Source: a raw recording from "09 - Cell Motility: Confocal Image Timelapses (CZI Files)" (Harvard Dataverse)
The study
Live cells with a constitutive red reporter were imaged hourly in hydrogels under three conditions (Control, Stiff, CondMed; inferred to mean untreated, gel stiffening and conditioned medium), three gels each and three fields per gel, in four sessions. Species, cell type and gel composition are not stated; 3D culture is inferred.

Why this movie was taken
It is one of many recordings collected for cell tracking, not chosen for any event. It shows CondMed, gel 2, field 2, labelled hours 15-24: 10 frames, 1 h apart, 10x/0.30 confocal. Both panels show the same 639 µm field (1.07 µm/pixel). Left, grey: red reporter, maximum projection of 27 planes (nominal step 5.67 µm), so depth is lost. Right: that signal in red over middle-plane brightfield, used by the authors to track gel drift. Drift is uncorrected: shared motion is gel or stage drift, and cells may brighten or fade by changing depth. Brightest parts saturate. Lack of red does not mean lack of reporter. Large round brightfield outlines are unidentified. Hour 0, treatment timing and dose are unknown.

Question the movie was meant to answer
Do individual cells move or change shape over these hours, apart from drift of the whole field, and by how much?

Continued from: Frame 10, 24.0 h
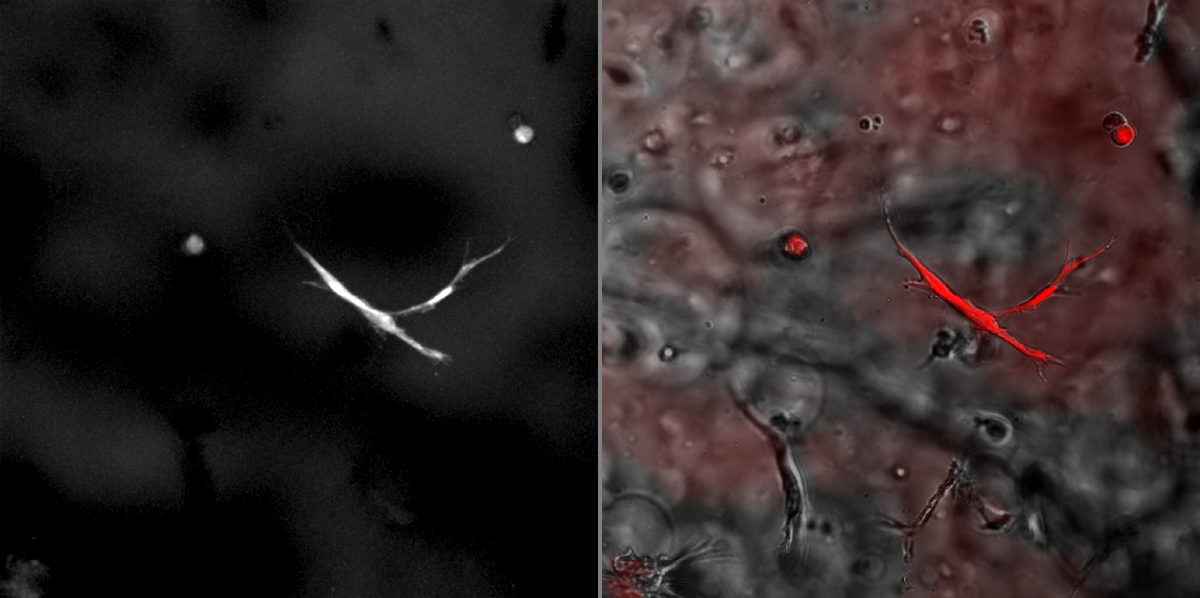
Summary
These reporter-expressing cells probably sit in a 3D gel, where actin-driven extension, adhesion and actomyosin retraction would together decide whether a protrusion becomes movement. Here the bright branched structure, one cell or two in contact, explored without advancing. Its fork reshaped from 16 h, withdrew a prong by 18 h, re-extended it by 19 h and was losing it again by 23-24 h. Its side arm grew a reporter-filled spur at 19 h that reached nearly 30 µm at 20 h and persisted to 24 h, while the original tip fluctuated. A process near the unforked end shrank by 18 h, lengthened at 21 h, shortened at 23 h and recovered at 24 h. Probably some adhesions held while others slipped, but the reporter shows neither adhesion nor force. In synthetic gels, dermal fibroblasts are likewise multipolar, with vinculin-rich protrusion tips (PMC3857815); whether these cells resemble them is unknown. The small cell beside the weakly labelled branched cell was the most active: processes beside it came and went along one round outline at 16 and 18-20 h, it rounded up at 21-22 h, moved along the same course at 23 h, and lost most of its reporter signal by 24 h. The isolated rounded cell and the touching pair never spread.

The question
Largely answered for this field. Individual cells change shape beyond drift, which is only about 0-2 µm per hour: protrusions of the bright structure commonly changed by 5-20 µm per hour while its shaft and junction held, and the small cell's process reached about 60 µm from end to end before retracting within an hour. Sustained migration was not shown. The small cell's centre shifted about 25 µm at 22-23 h, and an outline that is probably the same cell lay roughly 20 µm farther at 24 h, but the fading leaves that second step unconfirmed. By 24 h the touching pair had shifted about 14 µm and rotated, and the isolated cell had moved 7-8 µm and back, each inside an outline that stayed still; these are movements within a space, not gel displacement or demonstrated migration. Reporter brightness and haze dip and then rise in the same way in a control field and another conditioned-medium field, so they do not report expression. One field cannot show a conditioned-medium effect.

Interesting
The small cell followed with its body a route its process had probed several times. It may reuse a firm or adhesive interface around the round object. Confidence is good for the repeated extension, since nearby objects kept focus, and low for the cause. Its late fading could mean membrane failure; 10-minute 3D imaging with a membrane dye and viability dye would test this.

The spur lasted at least five hours while nearby tips fluctuated, and a faint line marked its path before reporter entered it. A pre-existing filopodium, retraction fibre or matrix strand may have guided it, and adhesions may then have matured. Persistence is fairly secure, the cause is a guess; image the matrix, paxillin and gel-bead displacement, then inhibit myosin or integrins.

In the touching pair, both cells are sharp in brightfield but only one is clearly labelled throughout. This weakens my earlier suggestion of a recent division, since sisters should share a constitutive reporter; chance contact, reporter silencing or leakage from a dying partner could explain it. That these unspread cells shift inside stationary outlines suggests they have little grip on the gel. Confidence is moderate for the asymmetry and low for its cause; nuclear and viability stains with earlier lineage imaging would discriminate.

